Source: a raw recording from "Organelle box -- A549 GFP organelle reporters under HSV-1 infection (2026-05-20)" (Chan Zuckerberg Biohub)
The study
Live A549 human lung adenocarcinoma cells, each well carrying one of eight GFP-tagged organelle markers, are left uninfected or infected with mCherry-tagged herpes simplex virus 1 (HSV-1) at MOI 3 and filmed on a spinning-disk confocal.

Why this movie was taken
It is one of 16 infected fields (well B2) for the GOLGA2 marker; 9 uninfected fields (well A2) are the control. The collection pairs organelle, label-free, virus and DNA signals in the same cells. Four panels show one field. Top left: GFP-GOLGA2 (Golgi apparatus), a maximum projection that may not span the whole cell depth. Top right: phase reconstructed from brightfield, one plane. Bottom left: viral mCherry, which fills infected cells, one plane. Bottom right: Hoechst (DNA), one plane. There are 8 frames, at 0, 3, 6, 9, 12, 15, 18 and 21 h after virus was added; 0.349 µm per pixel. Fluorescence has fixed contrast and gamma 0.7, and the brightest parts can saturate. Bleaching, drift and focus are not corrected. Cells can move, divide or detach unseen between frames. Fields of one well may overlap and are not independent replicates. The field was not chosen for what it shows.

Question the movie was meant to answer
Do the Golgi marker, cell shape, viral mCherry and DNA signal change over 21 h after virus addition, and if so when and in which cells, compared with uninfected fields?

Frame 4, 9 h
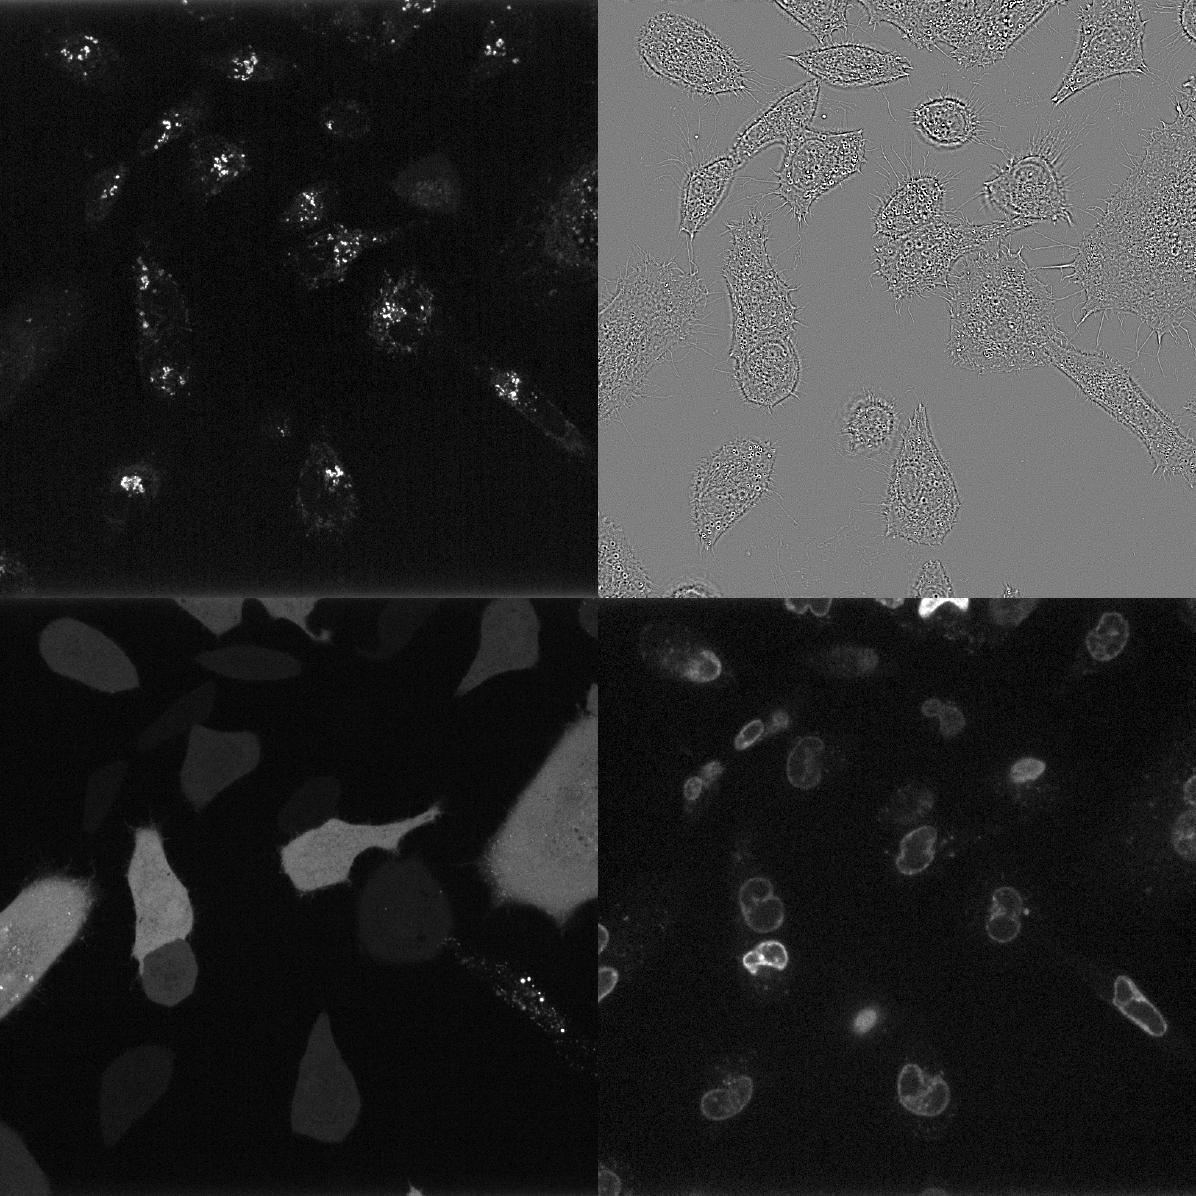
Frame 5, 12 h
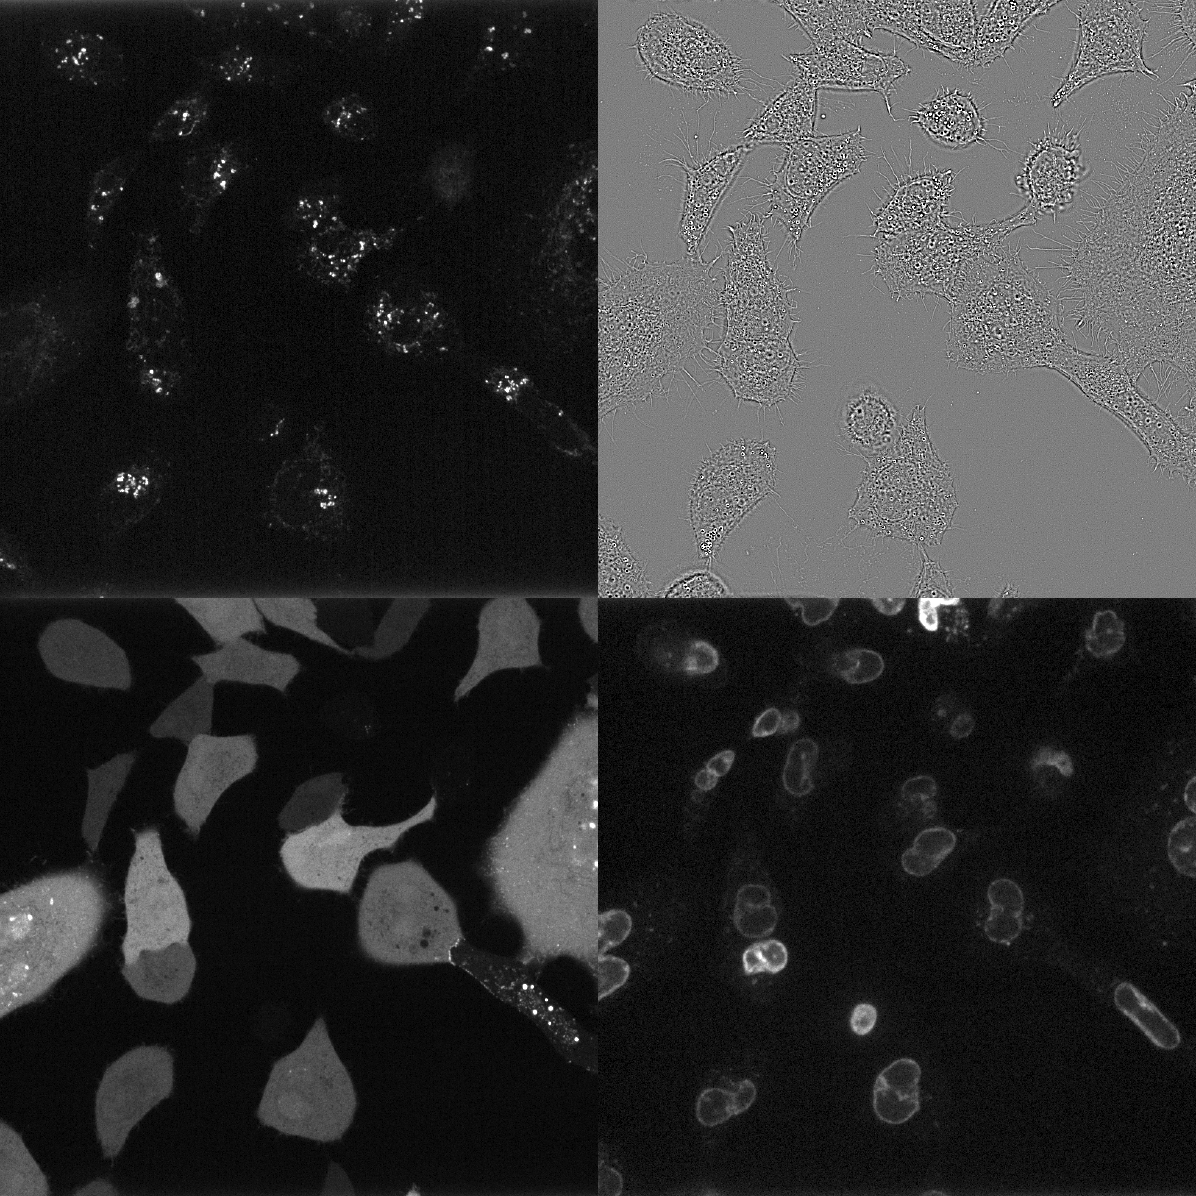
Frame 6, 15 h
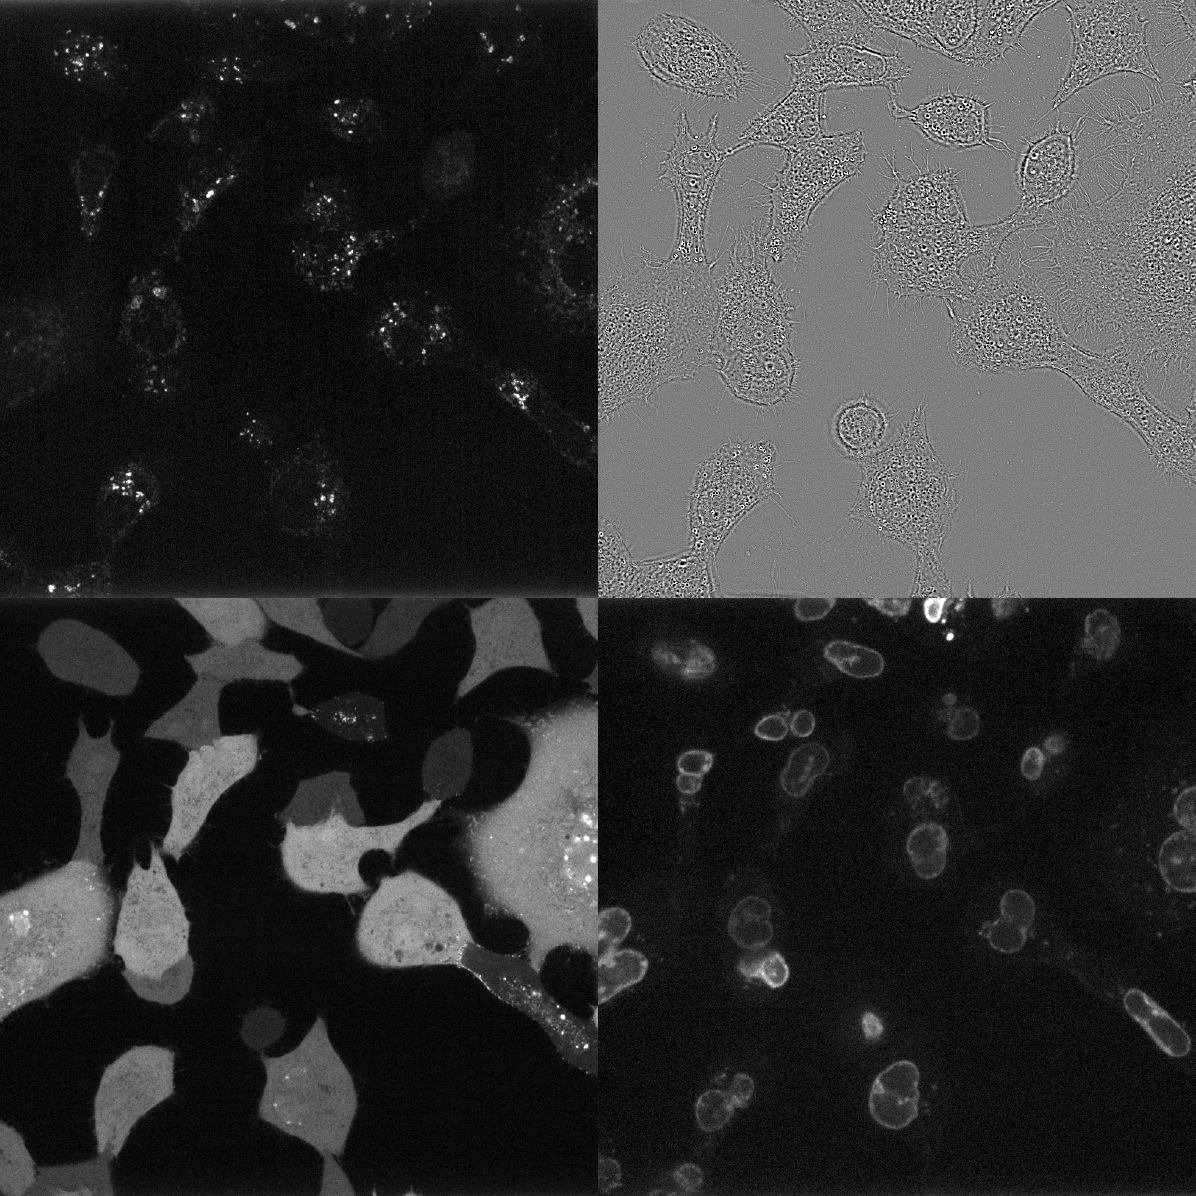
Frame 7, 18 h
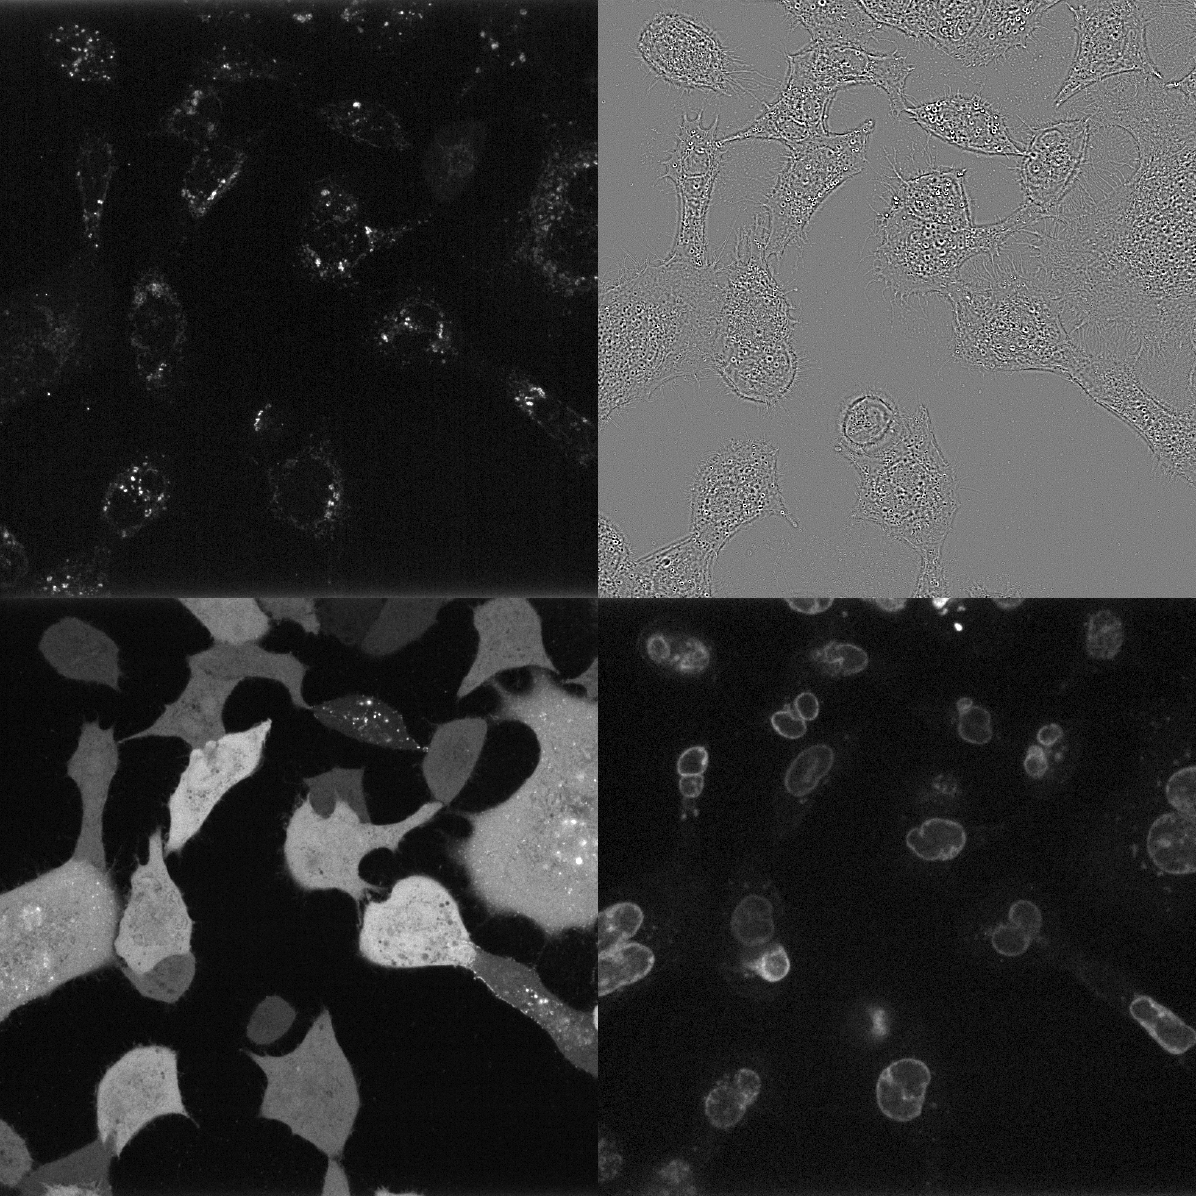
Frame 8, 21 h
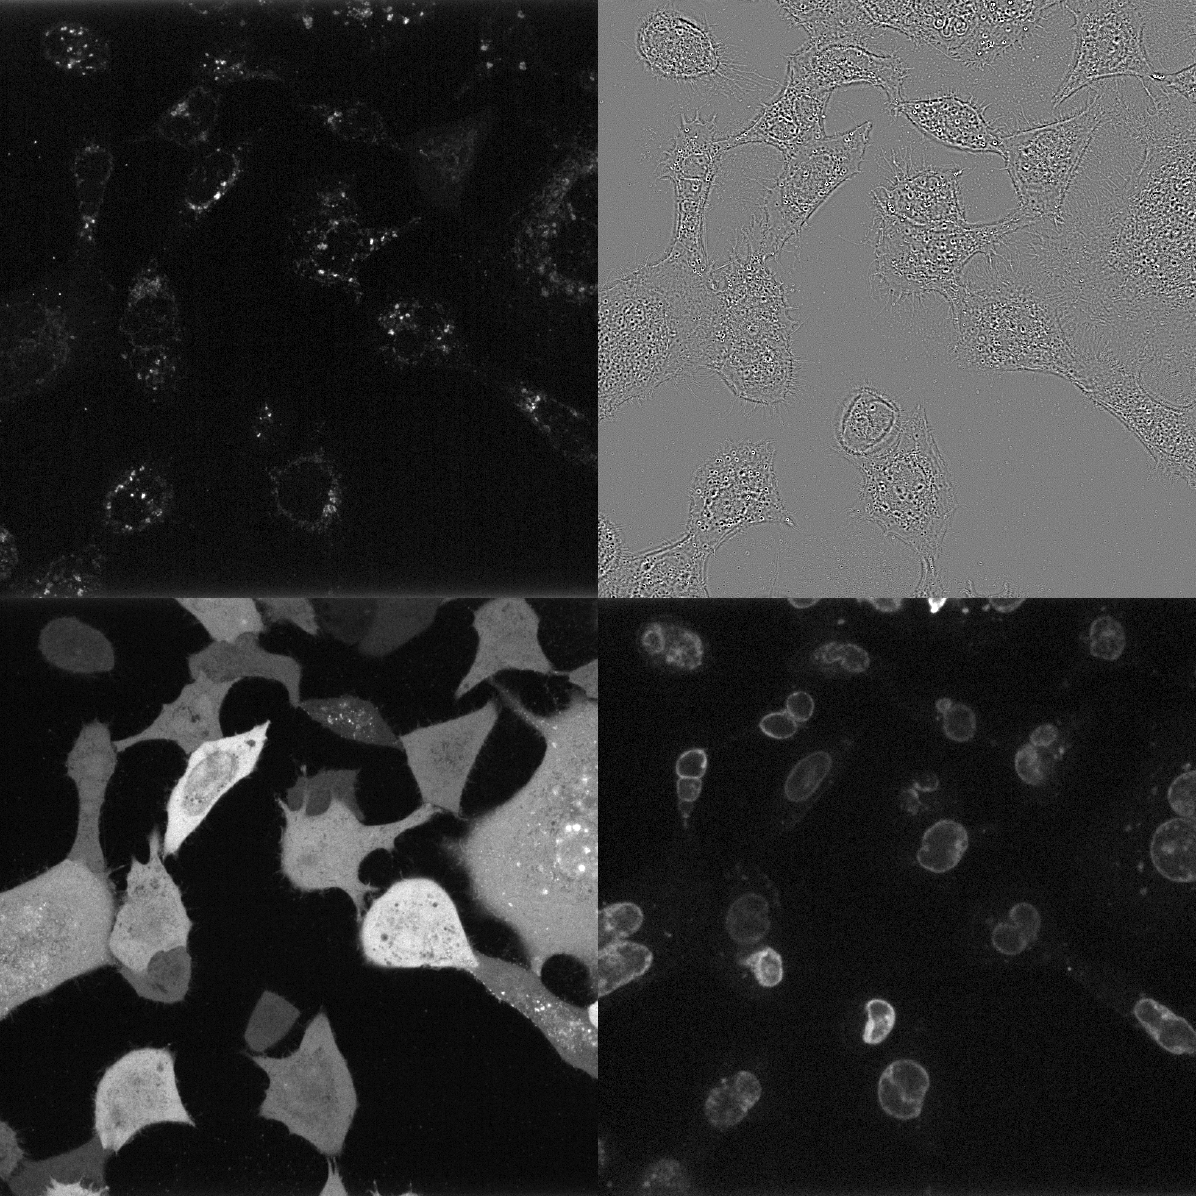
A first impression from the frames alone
Two cells express viral mCherry as puncta first and diffuse signal later, the reverse of the rest of the field. Seen: most cells fill evenly with mCherry. The elongated right cell instead shows bright puncta with almost no diffuse signal at 9 h, and gains diffuse signal from 12 to 21 h. The upper cell repeats this from 15 h. The elongated cell already had dark, Hoechst-rimmed compartments at 6-9 h, and the upper cell's Golgi had split at 12 h with mCherry barely detectable. Both therefore look well into infection without the usual reporter fill. The large right-edge and left-edge cells show both patterns, an even fill first and nuclear foci from 12 h. Inference: concentration-driven aggregation should favour the brightest cells, yet foci appear in the dimmest. One explanation is two reporter behaviours in the stock, for example a subpopulation whose mCherry is fused to a structural protein. Large cells would catch more particles and so show both. Alternatives are a different stage of infection, a fusion protein that assembles before a soluble pool builds up, or host-cell state.

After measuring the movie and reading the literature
Some infected cells show spotted viral red signal
In the same herpes-infected well, most cells fill evenly with the virus's red reporter, but roughly one cell in eight to one in four carries dense bright red spots in the nucleus, the cytoplasm or at cell borders, for a reason these movies cannot settle.

In this HSV-1-infected A549 well most cells fill evenly with viral mCherry, but a subset carries bright puncta. Why cannot be decided here: the construct is not stated and no capsid marker, purified stock or close time series exists.

Of the two cells named, one clearly fits. The elongated cell has no spots at 6 h, then 50 at 9 h over cytoplasm barely above background (0.016 against 0.008), and fills later. Its brightest foci are inside the Hoechst ring; smaller ones are cytoplasmic, with beads along a cell junction. In the upper cell puncta and fill rise together. The large left-edge cell is already punctate at 6 h, so the contrast with the rest of the field was overstated.

The pattern repeats in 3 of 3 further infected fields and is absent from 2 of 2 uninfected ones. Over four infected fields, 12 of 66 cells at 9 h and 13 of 103 at 21 h are densely punctate by a relative threshold, 7 of 66 and 32 of 103 by an absolute one. Spots are concentrated in some cells under every threshold (at 9 h 39-40 of 66 cells have none, against 9-12 expected at the two main thresholds). Implanted test spots showed that the relative threshold misses weak spots in bright cells, whereas the absolute one recovers at least 80%.

That control changed the reading. With the sensitive threshold 11 of 44 early-smooth tracks later become punctate, so the two classes are not fixed. Correlation with diffuse brightness changes sign with the threshold. Density increases with cell area at 12-15 h (rho 0.31-0.34), as coinfection predicts, but not with the relative threshold. Puncta at the first dim frame occur in only 6-13 of 63 tracks at the two main thresholds.

The localisation resembles a tagged capsid. Pseudorabies VP26-mRFP gives nuclear then cytoplasmic puncta, while a soluble reporter fills cells (PMC3116869). Tagged HSV-1 VP26 forms nuclear aggregates depending on cell type and stage (PMC3432071). Unintended reporter variants arise by recombination within an HSV-1 stock (PMC4664988). A mixture of soluble and fused reporter genomes (about 40%) and a clonal fusion virus with variable stage or stoichiometry (about 35%) are nearly equal. Both are inference.

Single planes every 3 h can hide spots or an earlier fill, so the order of events is less secure than the existence of the two patterns. What remains is modest and practical: a channel documented as filling infected cells contains a punctate subpopulation, so mean mCherry should not be read as one quantity in every cell. This rests on one well.

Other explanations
1. One clonal fusion virus with cell-to-cell differences in stage, or in the ratio of fusion to its viral partners (about 35%, close to the leader). For: 11/44 late converters, rising dense fraction with time under the absolute threshold (7/66 to 32/103), continuum. PMC3432071 reports dependence on tag, cell type and stage. Against: many smooth bright cells for 12-15 h.
2. Soluble mCherry in lysosomes or autophagosomes, or taken up from neighbours (about 12%). For: a few spot clusters sit where there is almost no fill. Against: brightest spots lie inside the nucleus in the elongated cell.
3. Amount- or host-state-driven aggregation of a soluble reporter (about 10%). The amount relation depends on threshold: rho with diffuse -0.11 to -0.36 (relative), +0.13 to +0.38 (absolute). So amount is at most a weak predictor; a small positive role is not excluded.
4. Imaging artefact (<3% for the existence of puncta). GFP alone is a maximum projection; mCherry and Hoechst are single planes, so projection cannot stack mCherry onto nuclei, though axial blur can. The single plane and 3 h gap can create apparent order: an earlier fill, a short punctate stage or spots out of plane would be missed. Gamma was inverted before measuring; saturation <=1.2% of pixels.

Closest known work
PMC3116869 (opened), nearest: pseudorabies virus; VP26-mRFP gives nuclear then cytoplasmic red puncta, dTomato from a second recombinant fills cells, dual infection shows both kinds of label. Same: the two patterns and compartments. Differs: virus, neurons, deliberate mixture with known constructs.
PMC4664988 (opened): recombination in an HSV-1 Brainbow strain gave unexpected nuclear mCerulean in 24 of 200 mCerulean plaques; also discusses FP-VP26 nuclear aggregates. Same: reporter localisation can diverge within one HSV-1 stock. Differs: NLS swap between homologous FPs, not puncta.
PMC3432071 (opened): tagged VP26 forms nuclear aggregates depending on tag, cell type and stage. Same: nuclear foci. Differs: defined fusion viruses; no even-fill class in the passages read.
PMC12716837 (not opened, abstract only): eYFP-VP26/gM-mCherry HSV-1 imaging.
Left as new: only that this public dataset's 'cell-filling' reporter has a punctate subpopulation.

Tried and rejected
Withdrawn after checking: 'smooth cells stay smooth' (first analysis 3 of 50 converted; sensitive threshold 11 of 44, and 13 of 52 at the 0.10 threshold). Withdrawn: 'brightness does not predict the pattern'; the sign changes with threshold. Withdrawn: 'no size effect'; absent with relative but present with absolute thresholds at 12-15 h. Early puncta sometimes fall below threshold by 21 h: 6 of 21 early-punctate tracks (relative), 1 of 19 (absolute). Bleed-through from Golgi GFP rejected. Diffuse nuclear/cytoplasmic ratio higher in punctate cells at 12 h (1.05 against 0.96, p 0.0007) but not at 6 or 9 h, and spot light may contaminate it; not relied on. Dim, background-level tracks in a check were removed in a check. Masks can include halos or merged cells.

